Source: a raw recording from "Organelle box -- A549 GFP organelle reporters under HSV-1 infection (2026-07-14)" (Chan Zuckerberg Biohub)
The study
Live A549 human lung adenocarcinoma cells, each well carrying one GFP-tagged organelle marker, were left uninfected or infected with mCherry-tagged herpes simplex virus 1 at MOI 3, and imaged every 3 h on a spinning-disk confocal. For this marker, 18 uninfected fields (wells A4, B4) and 32 infected fields (wells C4, D4) were filmed.

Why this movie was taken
It is one field of the uninfected control, well B4; no virus was added to it. Top left: GFP-tagged MAP1LC3B, a marker for autophagosomes, as a maximum projection that may not span the cells' whole depth. Top right: label-free phase, one plane. Bottom left: the channel for the virus's mCherry, one plane. Bottom right: Hoechst (DNA), one plane. There are 7 frames, at 0, 3, 6, 9, 12, 15 and 18 h after virus was added to the infected wells; 0.351 µm per pixel, no scale bar or printed clock. Cells can move, divide or detach unseen between frames. Fluorescence is shown at fixed contrast with gamma 0.7, and the brightest parts can saturate. Bleaching, drift and focus are not corrected. Fields of one well may overlap. The field was not chosen for what it shows and may be uneventful.

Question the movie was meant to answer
Without virus, do the amount and distribution of the MAP1LC3B signal, the cells' shape and number, and their nuclei change over 18 h, and if so how?

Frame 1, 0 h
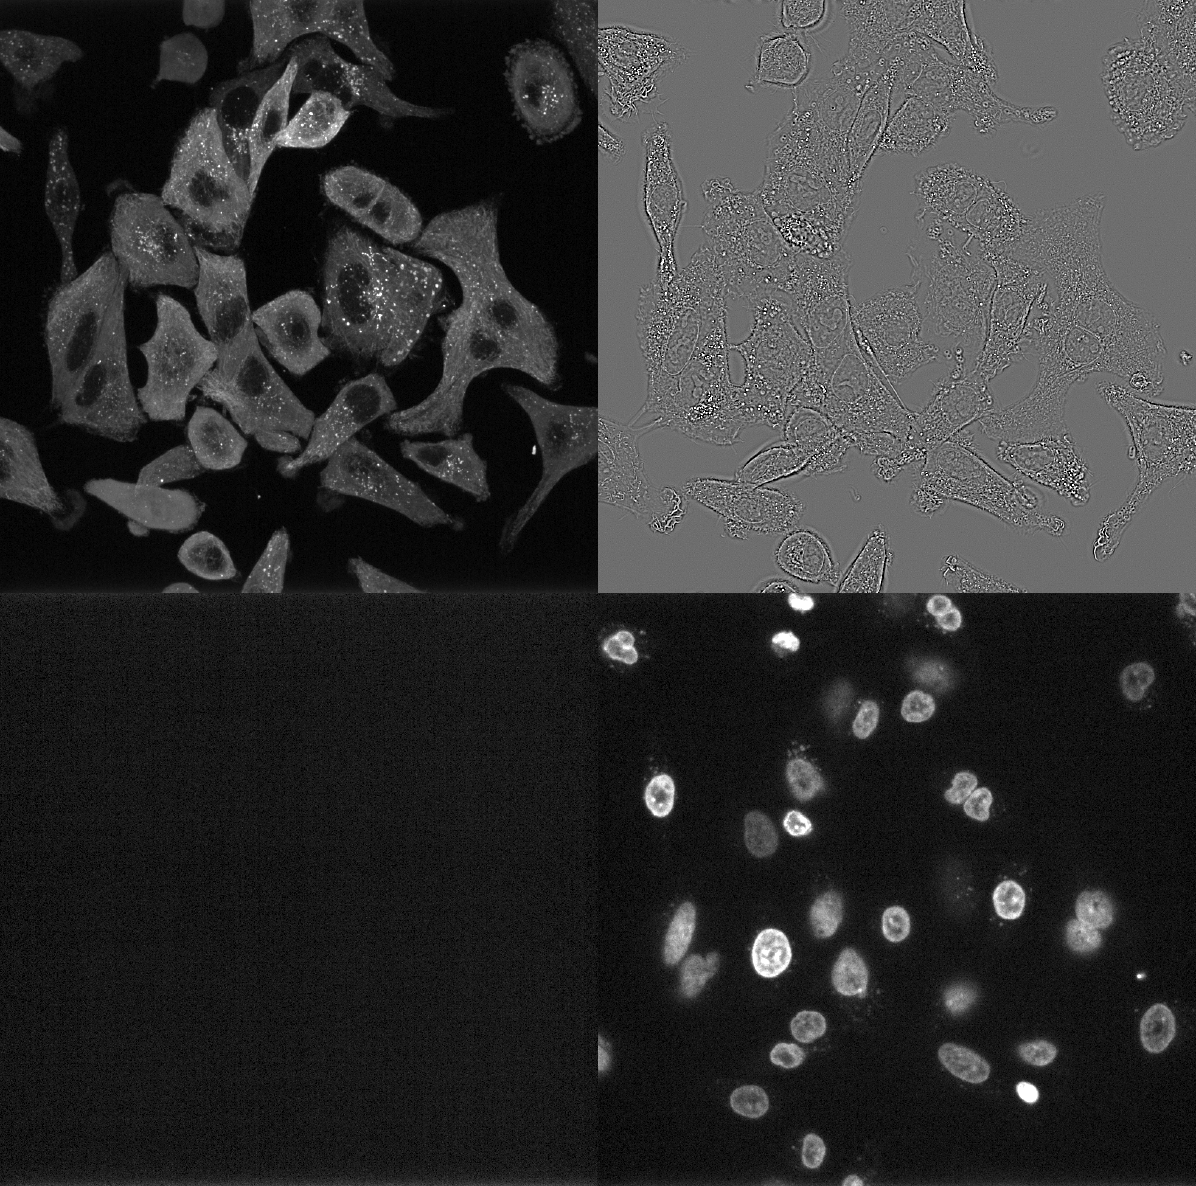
These A549 lung carcinoma cells are running autophagy at what is probably a basal level, with wide differences from cell to cell. MAP1LC3B normally exists as a soluble pool, and when it is coupled to phosphatidylethanolamine it sits on forming and completed autophagosomes. Haze therefore reports mainly the soluble pool and puncta mostly autophagosomes, although puncta can also be autolysosomes or aggregated tag. Puncta number reflects formation balanced against lysosomal clearance, so it cannot by itself give flux.

Most cells here hold a diffuse cytoplasmic pool, weaker over the nucleus, with a few small puncta. In the large binucleate cell the haze is drawn into aligned fibres, perhaps tag along microtubules, which LC3 is known to bind (PMC2843706). Two touching central cells, one with a very Hoechst-dim nucleus and one with a bright nucleus, both carry many large, bright puncta, which could mean more induction, slower clearance or higher expression. The cells are mostly spread, polygonal or spindle-shaped, in a loose island with open substrate left to grow into. Most nuclei are oval with textured chromatin. Some are lobed or paired; one upper pair already has a straight seam running between its nuclei, so these are probably two daughters of a recent division, while others may be binucleate. A few nuclei are small and intensely Hoechst-bright, so condensed, perhaps dying or mitotic. Faint Hoechst specks beside some nuclei may be dye in lysosomes or mitochondrial DNA.

The mCherry channel shows no cell-associated signal, as expected without virus. The next 18 h will show how far growth, motility and culture time alone shift this baseline.

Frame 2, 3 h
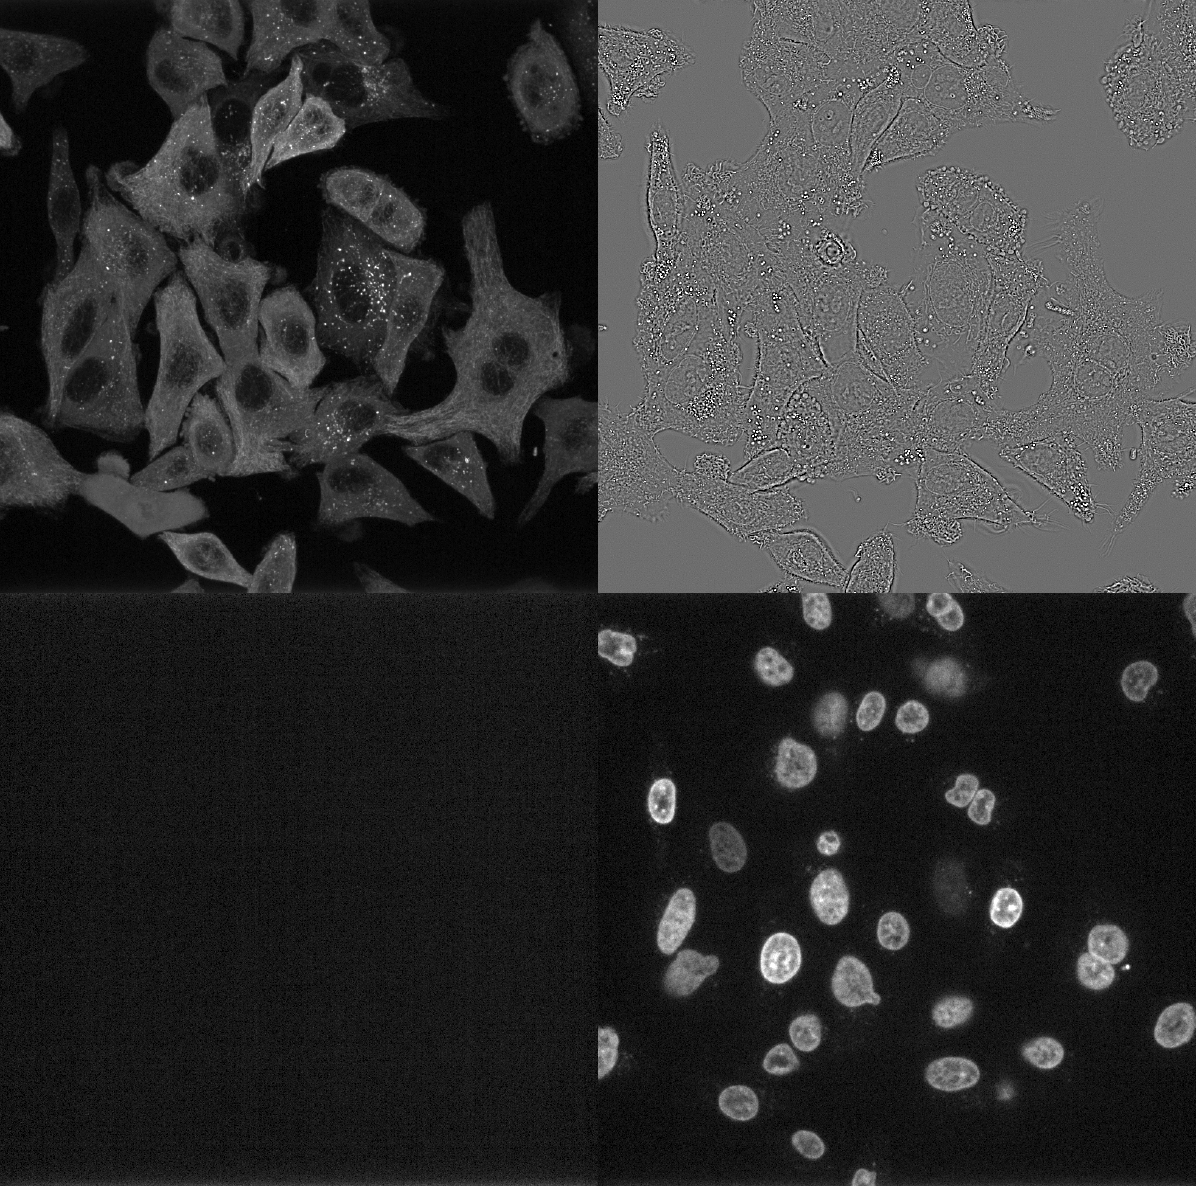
The island is spreading and recovering from division, and its MAP1LC3B signal is weakening as it does so. Two rounded cells at its upper edge had compact, very Hoechst-bright nuclei at 0 h; flattened cells with larger nuclei and dark nucleolus-like areas now lie there, so they were probably sisters leaving mitosis. A rounded cell near the lower edge has become spindle-shaped, and several neighbours have broadened, raising cell cover from about 44% to 50% of the field by adhesion and protrusion.

Mean MAP1LC3B per cell area has fallen by about 15%, and the number of bright puncta around a typical nucleus has roughly halved, while counts that include faint puncta barely changed. Flattening that thins and dilutes the signal, clearance of large autophagosomes, focus or bleaching could each contribute. The central Hoechst-dim cell is an exception: it keeps its puncta, gathered as before mainly on one side of its nucleus, whereas its neighbour has lost many of its large peripheral ones.

The upper nuclear pair still has a seam between its nuclei, favouring two sisters; the large right-hand pair shares one cell and is probably binucleate. The small bright nucleus mid-island is smaller and dimmer beneath a rounded, refractile body, which suggests a dying cell. Another compact bright nucleus, lower in the island, is now only a faint blur, so it has probably left the focal plane. mCherry remains absent.

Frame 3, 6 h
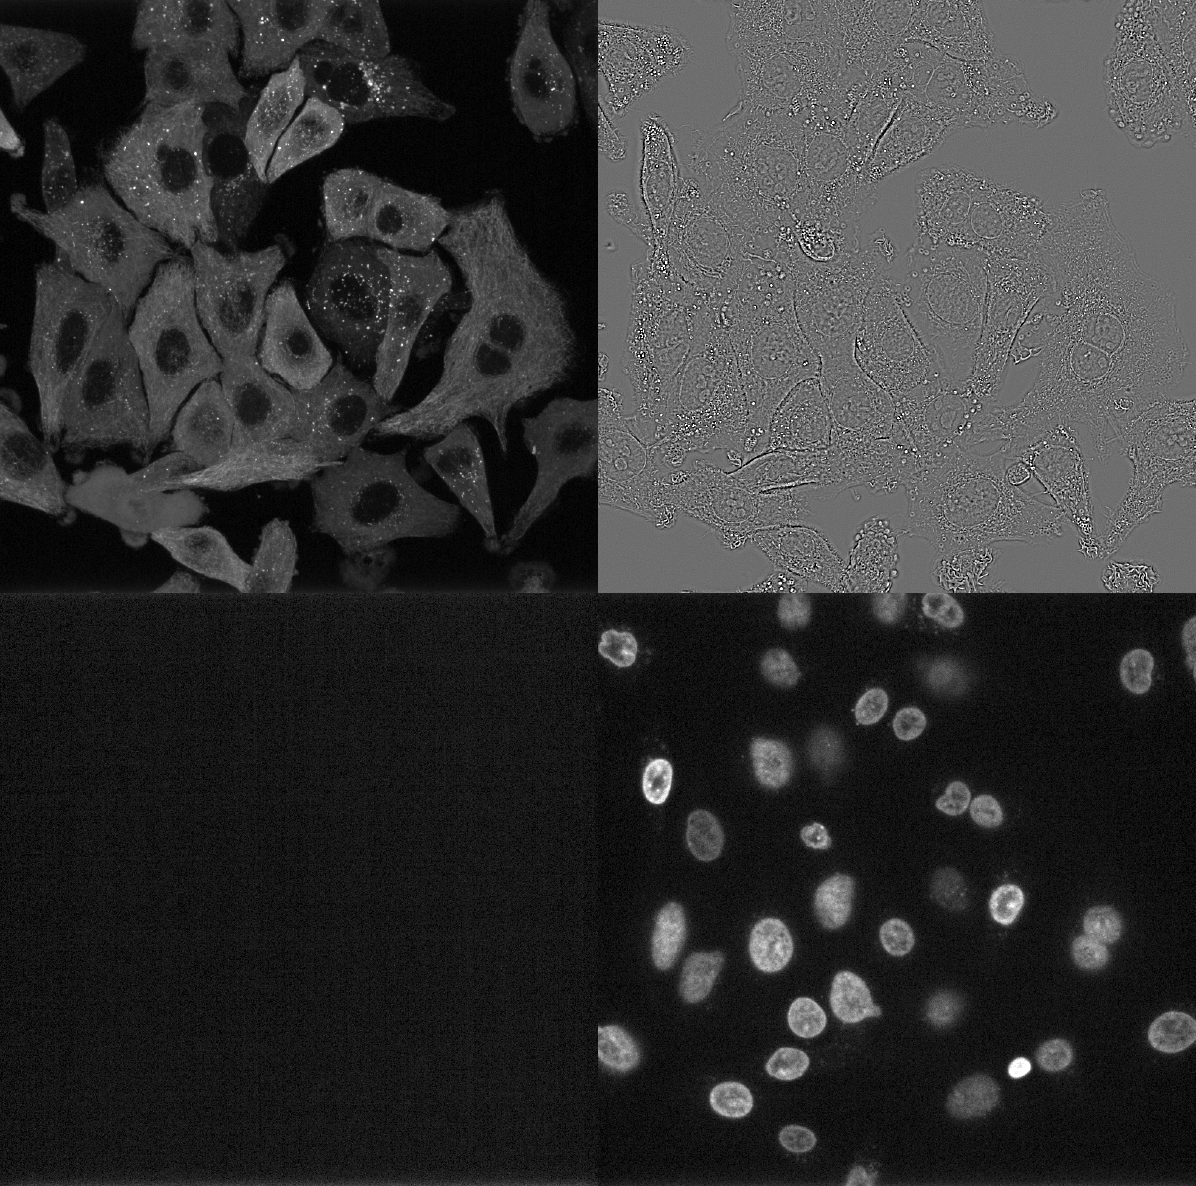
The cells keep spreading and rearranging, with no shared rise in autophagy: bright puncta per cell area are on average as dense as at 3 h. The large binucleate cell still shows aligned, fibrous MAP1LC3B haze, and a newly elongated cell near the lower edge shows it too. LC3 is a microtubule-binding protein (PMC2843706), so this may be tag along filaments. Several left-side and lower-island cells show fewer distinct puncta, while some upper cells keep theirs; clearance or a focus shift, since many nuclei are blurrier, could explain this. The central Hoechst-dim cell's puncta now surround its nucleus evenly, so the earlier one-sided gathering was transient, perhaps because motor transport redistributes autophagosomes.

The upper nuclear pair has moved apart as its two halves spread, with the boundary between them still apparent, as expected of sisters separating after division. The large right-hand pair still shares one cell.

The compact, intensely Hoechst-bright body that was sharp at 0 h and blurred at 3 h is sharp again beside a lower spindle cell. It is probably a pyknotic remnant that moved out of the focal plane and back. The suspected dying mid-island cell persists, its nucleus larger in outline than at 3 h and more irregular. mCherry remains absent.

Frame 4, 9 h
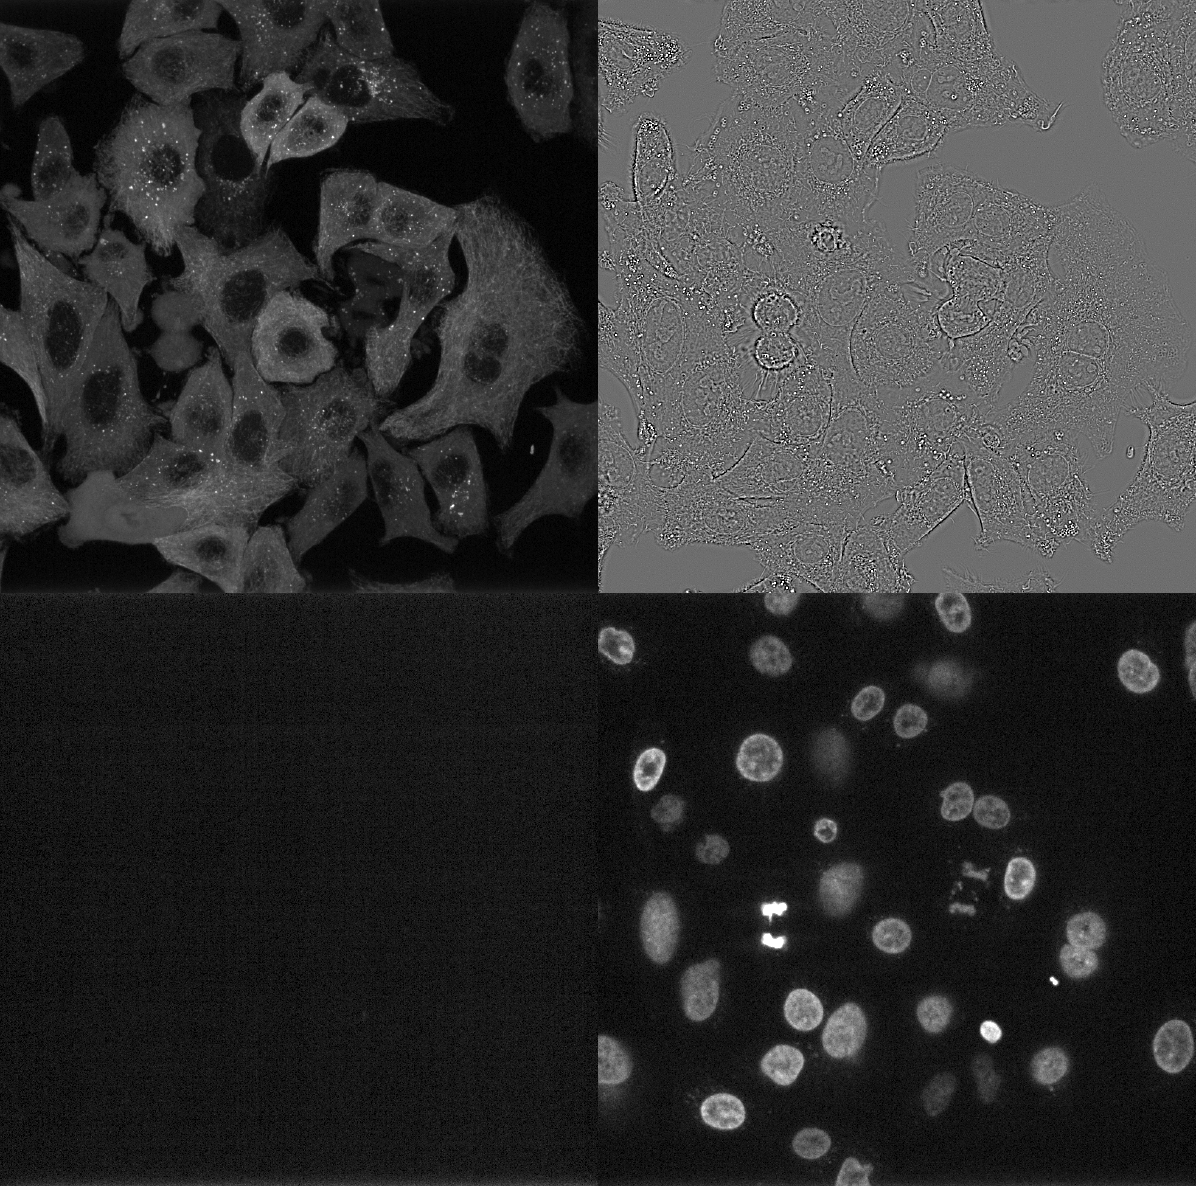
Proliferation now dominates, and the central cell rich in MAP1LC3B puncta seems to have entered mitosis. Where its nucleus lay, two chromosome masses have separated with chromatin fragments between them, inside a constricting outline: anaphase or early cytokinesis, probably with lagging chromosomes, though a single Hoechst plane could miss connecting material. Its bright puncta are mostly gone. In other cells CDK1 limits autophagosome formation during mitosis, so continued clearance could empty the pool, but a rounded cell may also extend beyond the projection.

A left-central spread cell has become two rounded, dim, nearly puncta-free daughters with compact Hoechst-bright chromosomes. Two other large cells, at the left and lower edges, have each apparently been replaced by two smaller cells with fainter nuclei, so they probably divided between frames.

Interphase neighbours keep mixed puncta; one upper-left cell's cluster around its nucleus. The suspected dying mid-island nucleus is smaller, the pyknotic body persists, and mCherry remains absent.

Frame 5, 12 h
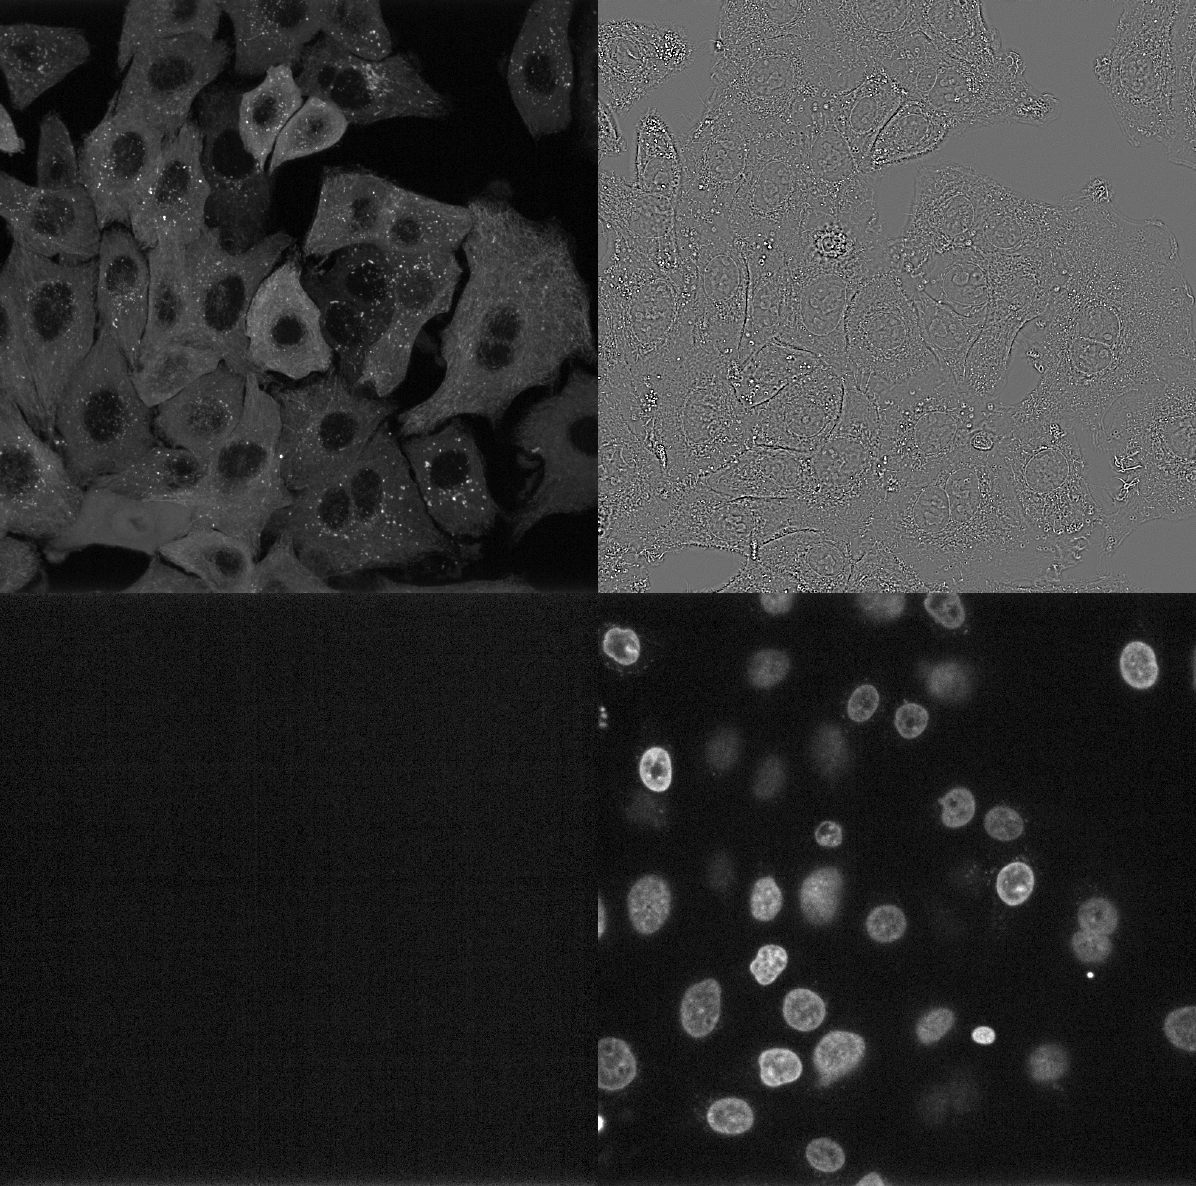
The cells are leaving mitosis and resuming interphase, and autophagosomes seem to re-form with them. The left-central anaphase pair has flattened into two cells with decondensed, textured nuclei, one of them lobed. The missegregating central cell also finished the step: two dark nuclear areas with nucleoli now lie in spread, dim cytoplasm. Their Hoechst signal is very faint. This lineage was already dim before division, and its in-focus anaphase chromosomes at 9 h were about a quarter as bright as those of the other dividing cell, so low dye retention probably adds to any focus effect. The fate of the lagging chromatin is not visible. MAP1LC3B puncta again surround these nuclei, fitting release of mitotic suppression, though some belong to an overlapping neighbour.

The upper-left cell with clustered puncta has apparently divided. Its two daughter areas together hold at least as many puncta as the mother did, so autophagosomes were probably shared out or re-formed rather than lost.

The two lower-edge cells, clearly separate at 9 h, now appear to share one broad, puncta-rich outline with their nuclei close together, so cytokinesis may have regressed, or the cells overlap tightly.

The suspected dying mid-island nucleus has not shrunk further, weakening that reading, while the pyknotic body persists. mCherry remains absent.

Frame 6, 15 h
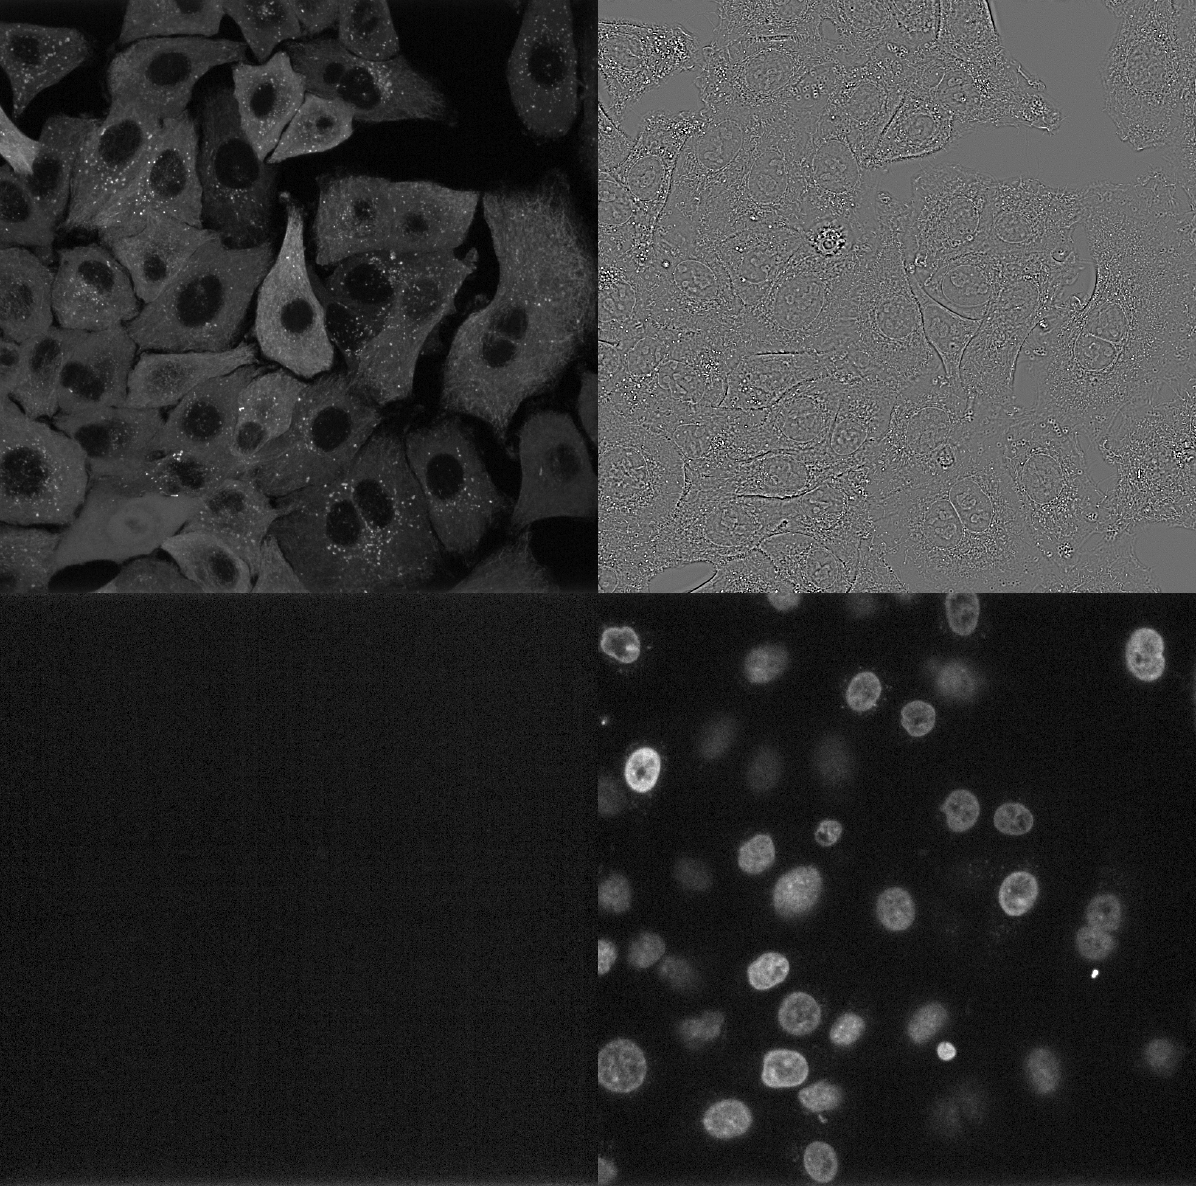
The cells continue to proliferate, and the island fills with smaller cells rather than shifting its autophagic state as a whole: mean MAP1LC3B and the density of bright puncta are nearly the same as at 12 h. Low in the island, one spread cell with a large nucleus has been replaced by two smaller cells with decondensed nuclei, so it probably divided and re-entered interphase between frames. On the left, two more large nuclei have given way to smaller, fainter ones, probably from further divisions, though crowding and migration obscure parentage.

Both probable sisters contain MAP1LC3B puncta, consistent with autophagosomes being inherited or re-formed after mitosis. The puncta-rich lower-right cell has lost nearly half of its distinct puncta, perhaps through lysosomal clearance. The central daughters and their neighbour keep about the same number of puncta, with only the brightest reduced. The lower-edge paired nuclei still share one puncta-rich outline, favouring a binucleate cell. A cell with a bright diffuse pool has elongated and extended a process into a gap, probably migrating.

The suspected dying nucleus has barely changed and the pyknotic body, now rounder, has shifted, as debris could. mCherry shows no clear cell-associated signal.

